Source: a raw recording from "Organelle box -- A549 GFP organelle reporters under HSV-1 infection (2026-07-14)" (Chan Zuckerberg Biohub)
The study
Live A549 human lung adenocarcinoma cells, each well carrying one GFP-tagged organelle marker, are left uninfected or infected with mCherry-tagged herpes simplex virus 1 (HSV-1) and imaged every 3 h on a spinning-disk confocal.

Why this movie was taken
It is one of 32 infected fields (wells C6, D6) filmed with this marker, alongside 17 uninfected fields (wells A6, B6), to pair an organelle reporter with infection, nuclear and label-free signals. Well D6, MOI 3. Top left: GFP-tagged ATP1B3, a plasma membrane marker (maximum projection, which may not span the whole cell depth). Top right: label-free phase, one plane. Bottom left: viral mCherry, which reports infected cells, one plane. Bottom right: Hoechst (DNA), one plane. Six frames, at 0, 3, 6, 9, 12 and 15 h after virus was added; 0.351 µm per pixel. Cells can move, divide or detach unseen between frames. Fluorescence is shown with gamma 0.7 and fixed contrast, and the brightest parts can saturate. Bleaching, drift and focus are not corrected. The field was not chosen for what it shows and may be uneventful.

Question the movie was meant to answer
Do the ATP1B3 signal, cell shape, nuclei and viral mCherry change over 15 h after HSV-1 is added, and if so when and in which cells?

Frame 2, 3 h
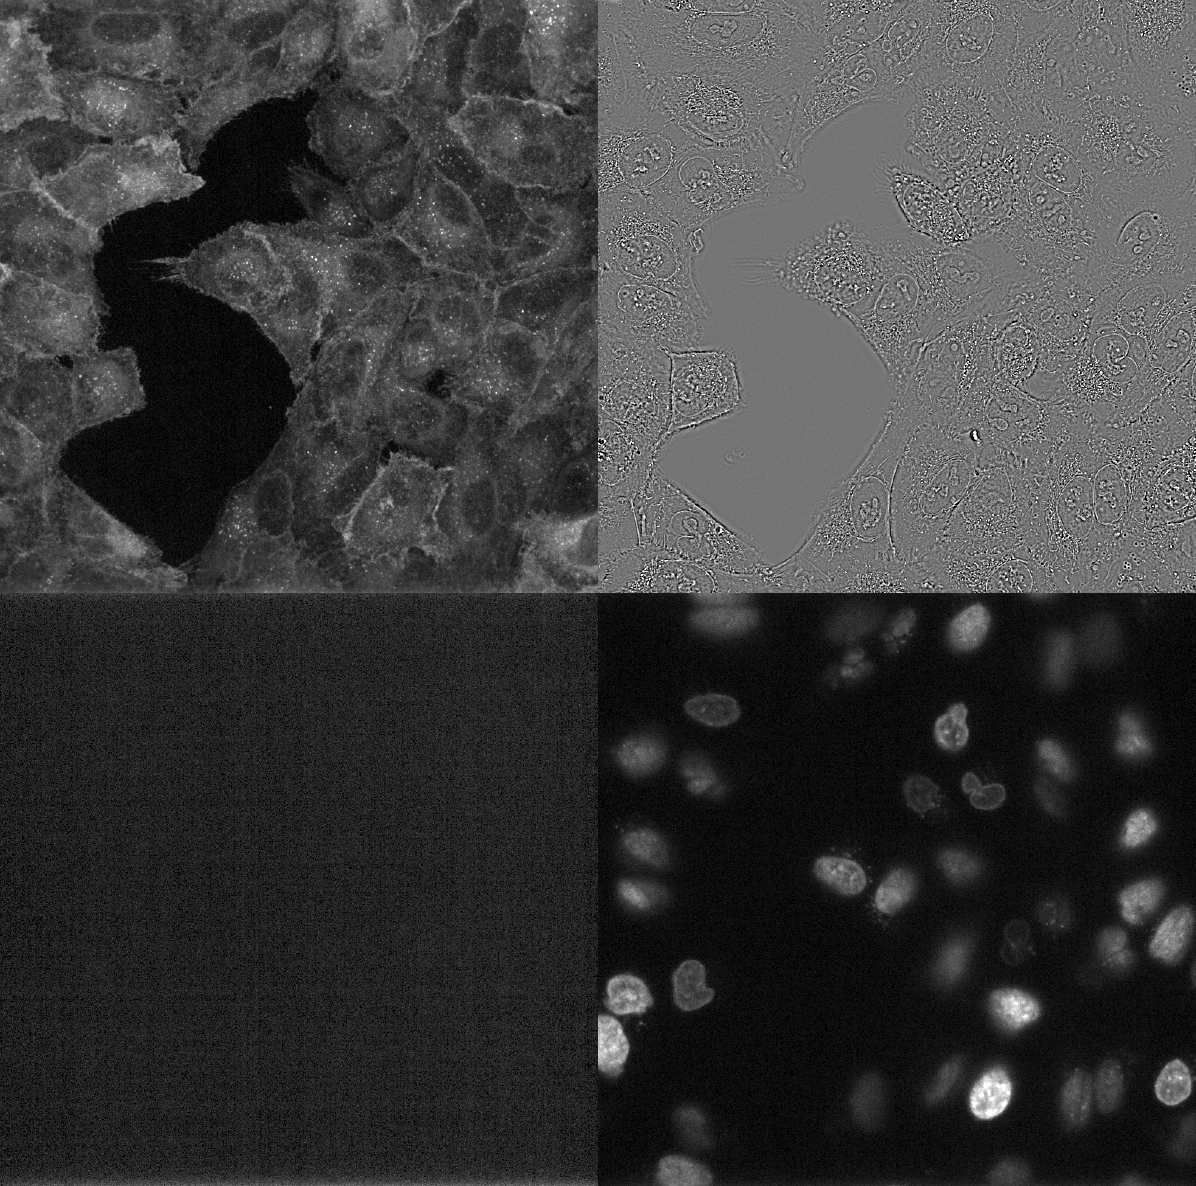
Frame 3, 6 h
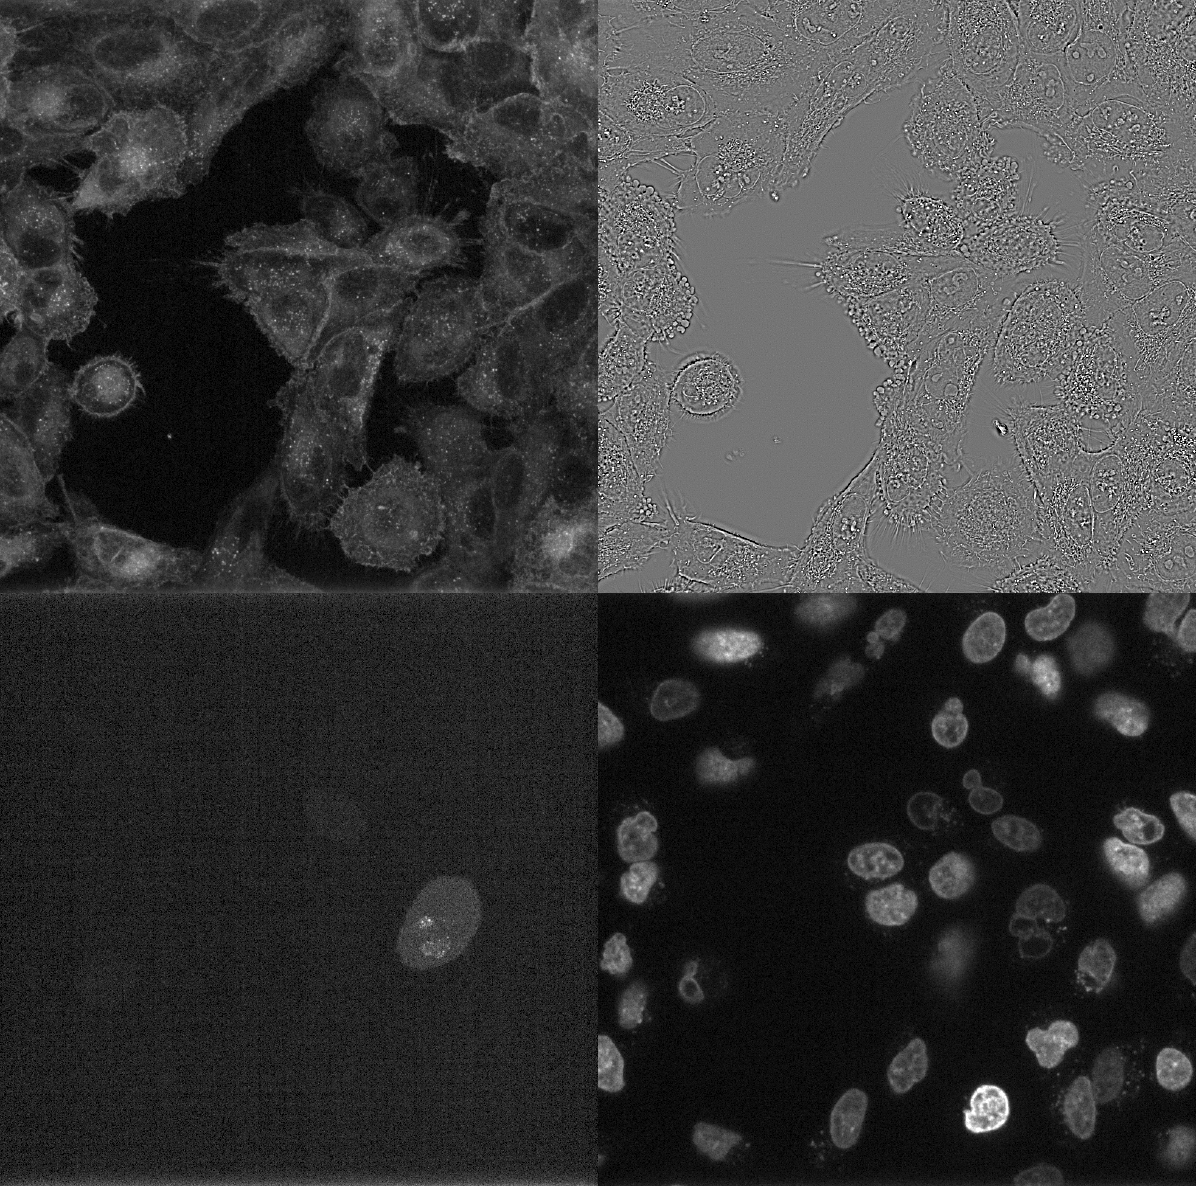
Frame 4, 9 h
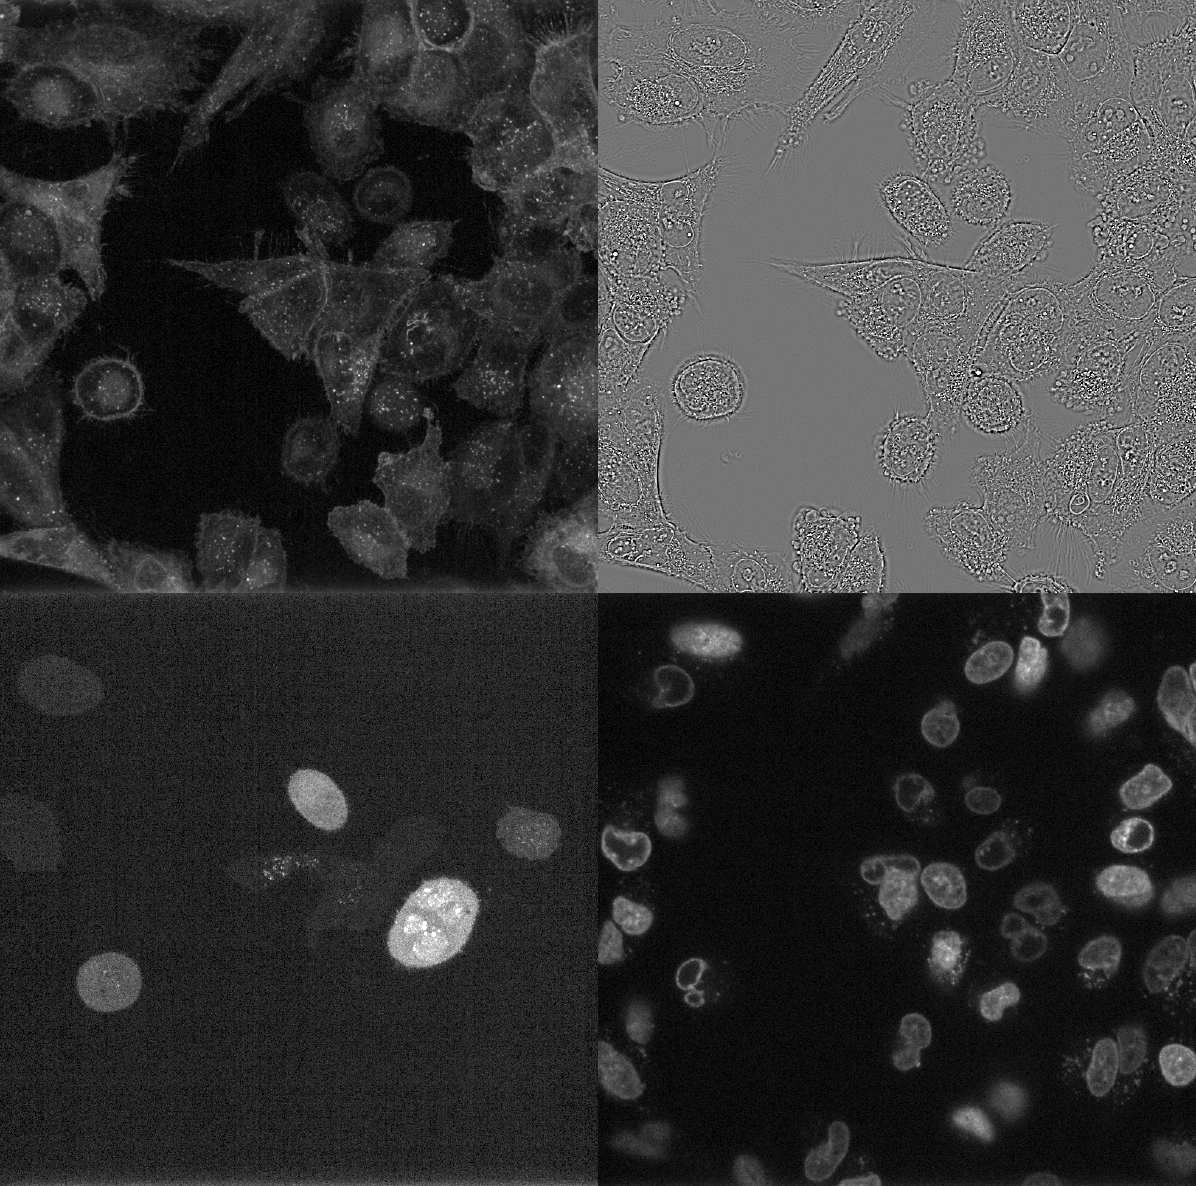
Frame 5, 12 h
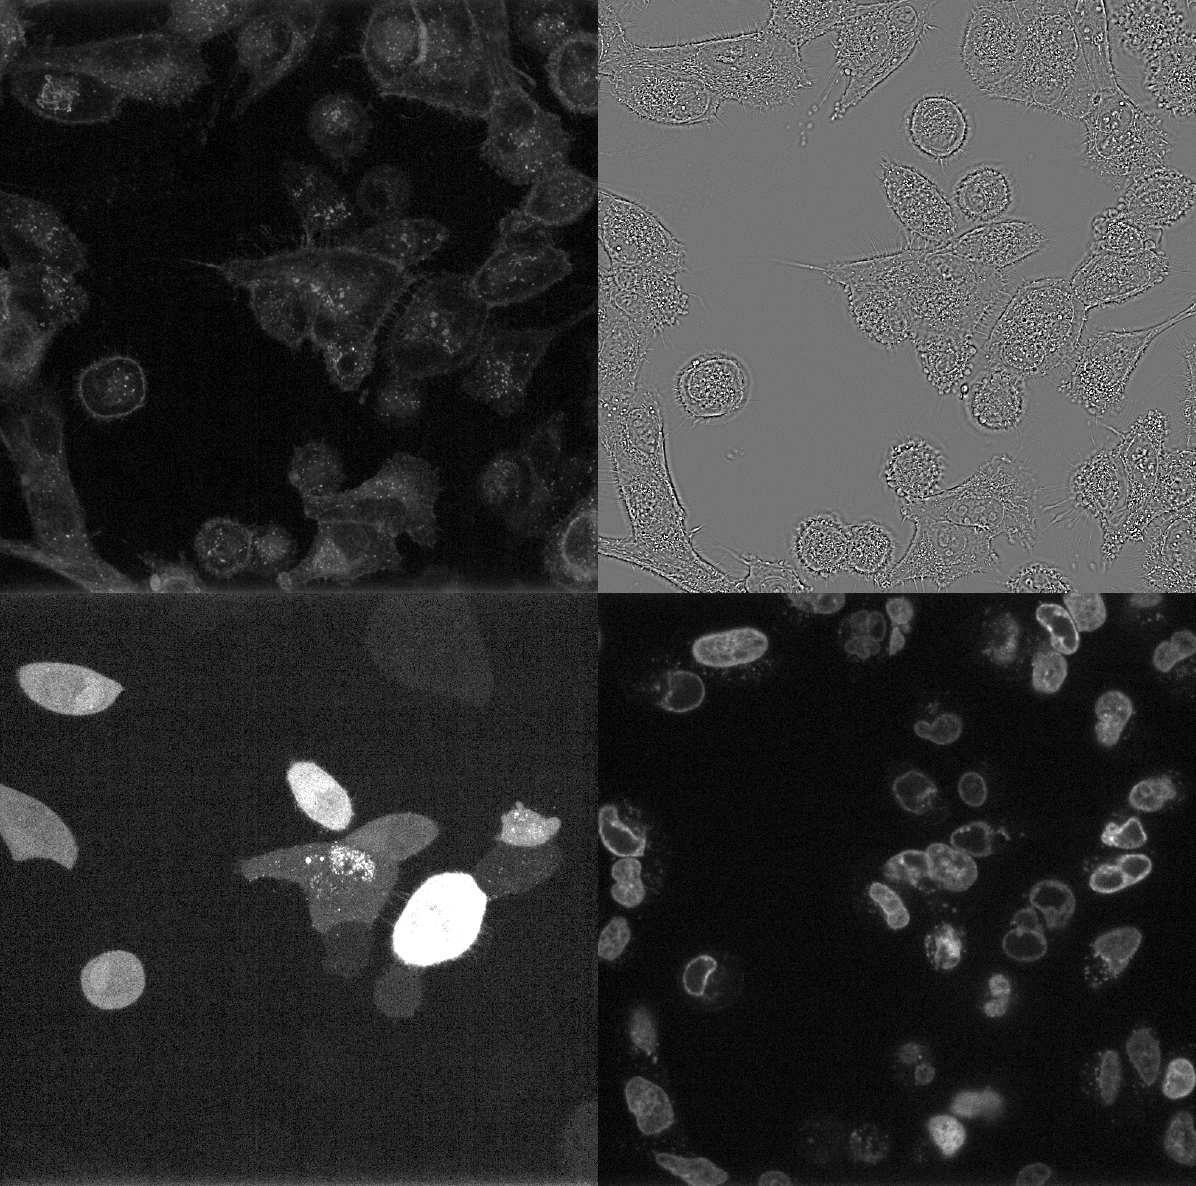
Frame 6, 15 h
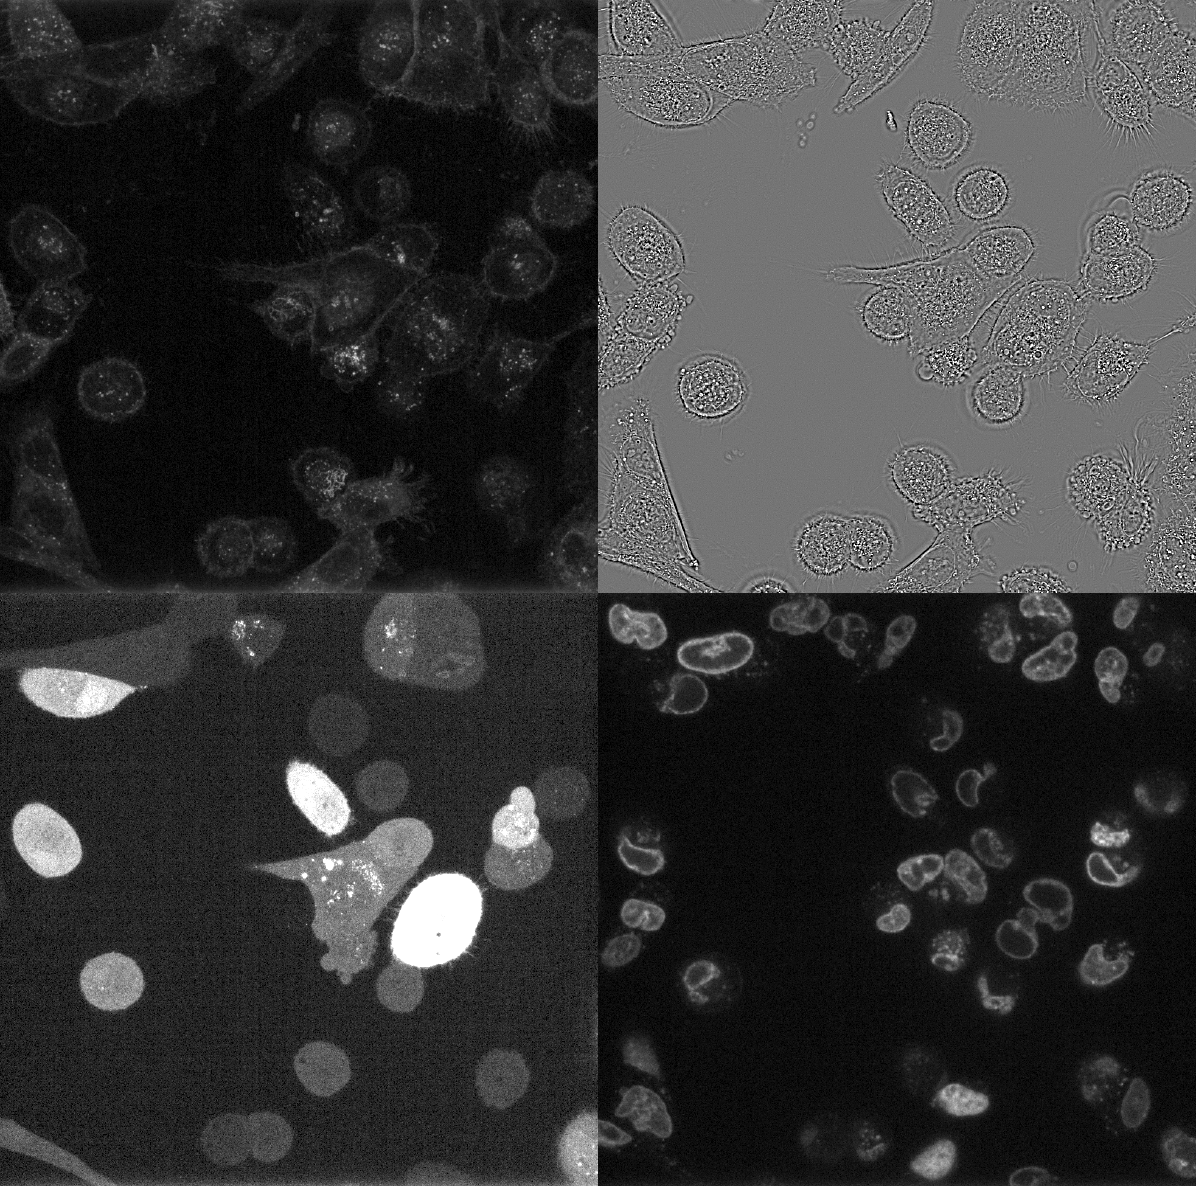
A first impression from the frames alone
Cells contract, bleb and round up hours before any viral reporter appears. Seen: at 6 h, with one clear and two faint positive cells, the whole sheet contracts, blebs along free edges and opens gaps. Several round cells negative at 12 h turn dimly positive at 15 h. Uninfected fields close their gaps, according to the earlier comparison. Inference: rounding may come from incoming tegument proteins or early gene products before this reporter, from a component of the inoculum, or from signals sent by infected neighbours. The synchrony at 6 h against very staggered mCherry suggests that the shape change is not triggered by reporter-stage expression.

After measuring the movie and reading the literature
Infected cells shrink before the viral reporter shows
Nine hours after herpes simplex virus was added, 17 of 36 lung cells with no detectable red viral marker had already contracted, blebbed or rounded, against none of 54 cells in uninfected wells, and 13 to 15 of those 17 turned red within six hours, so the marker most likely lags infection.

What decides the cause is missing: there is no early viral stain, inactivated virus, inhibitor or recorded mock inoculum. What can be shown is an order of events in some cells.

A549 cells exposed to HSV-1 pull away from one another. Cell-free area in the main movie rises from 14% to 42% by 15 h, while gaps in two uninfected fields close. All three other infected fields also open. This is a progressive loss of spreading, not a synchronous event: the step to 6 h is small, and field C6_4 shows none.

To test whether shape change comes before the reporter, I scored 134 shuffled phase crops at 9 h with red hidden. Contracted, blebbing or round cells made up 17 of 36 reporter-negative cells, 24 of 44 reporter-positive cells and 0 of 54 control cells. So contraction without detectable reporter is real in all four infected fields. Of the 17, 15 exceeded the red null by 15 h; two of those are weak, so 13 is safer. In the main movie, cell D blebs at 6-9 h, is round at 12 h with background red, and reddens at 15 h; E is round and negative at 9 h and red from 12 h. The reverse order also occurs: 20 of 44 red cells were not contracted, and some are bright while flat. Several cells the first reader called negative at 12 h were already faintly red.

My reading, inferred at about 75%, is reporter lag: infected cells contract under early viral products before enough mCherry accumulates. It fits the absence of red at 3 h, 85-90% of nuclei in red cells by 15 h, and tenfold rises per 3 h near onset. But turning red is the base rate: 13 of 19 non-contracted red-negative cells did so too, and 36 of 39 red-negative nuclei from 6 h. Later redness therefore cannot prove that a cell's own infection caused its contraction. Two to four of the 17 never became convincingly red, and four hand-picked blebbing cells in other fields stayed at background. Nuclear rim staining hinted at infection in negative cells but failed sharpness matching. Incoming virion proteins or neighbour signals remain possible; my neighbour-distance test was invalid.

The nearest paper opened, PMC7948757, sees ICP0 at 2-3 h and rounding as late gC-mCherry appears. What is left here is a modest count in A549 from two wells, and a caution: in these fields mCherry-negative does not mean unaffected, and probably not uninfected.

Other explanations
1. Incoming virion or tegument protein acting before new viral expression (about 10%). For: cells A and B retract by 3 h; equal contraction in red-negative and red-positive cells fits a cause upstream of the reporter. Against: most opening follows 6 h. An immediate-early cause fits the same facts. Untested: no inactivated virus or inhibitor.
2. Signals or mechanical release from infected neighbours (about 9%). For: a few blebbing cells not red by 15 h; late red cells could be secondary infections. Against: most contracted cells turn red. My distance test (rho 0.01) does not count, because its phase-texture shape measure missed 6 of 7 known contracted cells.
3. Inoculum or handling (about 5%). For: no record of mock inoculation. Against: progressive, not transient; controls close gaps.
4. Artefact as sole cause (about 1%). mCherry, phase and Hoechst are single planes, so red in a thin cell can be missed, and a cell could brighten by thickening into the plane. D and E are already round one frame before red appears, so this does not explain them; it could affect others. GFP is a maximum projection that fades, but gaps also open in phase. Fixed display contrast did hide weak red in the cells named above. With 3 h sampling, the lead is known only to the nearest frame.

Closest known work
NEAREST, PMC7948757 (opened, passages): live HSV-1 eYFP-ICP0/gC-mCherry in human fibroblasts, MOI 3. ICP0 appears at 2-3 h; cells usually start rounding at stage 3, when late gC-mCherry appears; stage 4 cells are rounded with blebs and thin protrusions; strong asynchrony. Same: rounding, blebs, asynchrony, early viral protein well before mCherry. Left as new: only a count in A549 of contraction before detectable diffuse mCherry (17 of 36 red-negative cells at 9 h), with no early marker and unknown promoter.
PMC5671993 (opened, passages): reporter onset varies by over 3 h between cells; late-gene onset later and noisier; shape not treated in passages read.
PMC6249643 (opened, passages): label-free HSV-1-GFP in HeLa, MOI 10, CPE from 8-10 h; no per-cell order of shape and reporter in passages read.
PMC5215335 (opened, passages): pUL7-pUL51 stabilises focal adhesions; mutants round faster.
PMC6570482 (opened, passages): abortively infected ICP4-negative cells exist; no rounding link in passages read.
PMC5850386 (opened, passages): cytoskeleton review. PMC10385634 (not opened, abstract only): ICP4-associated Rap1b activation.

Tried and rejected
Raw red threshold: false positives from fixed camera pattern; replaced by subtracting 14 control frames. GFP-only gaps: confounded by GFP fading. Hoechst core/rim: not robust to sharpness matching. Phase-SD as automatic shape score: failed its positive control (6 of 7 hand-identified contracted cells below threshold), so its shape-versus-fate and neighbour-distance nulls are discarded; only its fate base rate is kept. Replaced by blinded crop scoring: one scorer who had seen the fields before, one time point, nearest-nucleus linking, and red discs that can include a neighbour. My earlier wording that nearly all tracked cells turn red held for the hand-picked main-movie ROIs only.

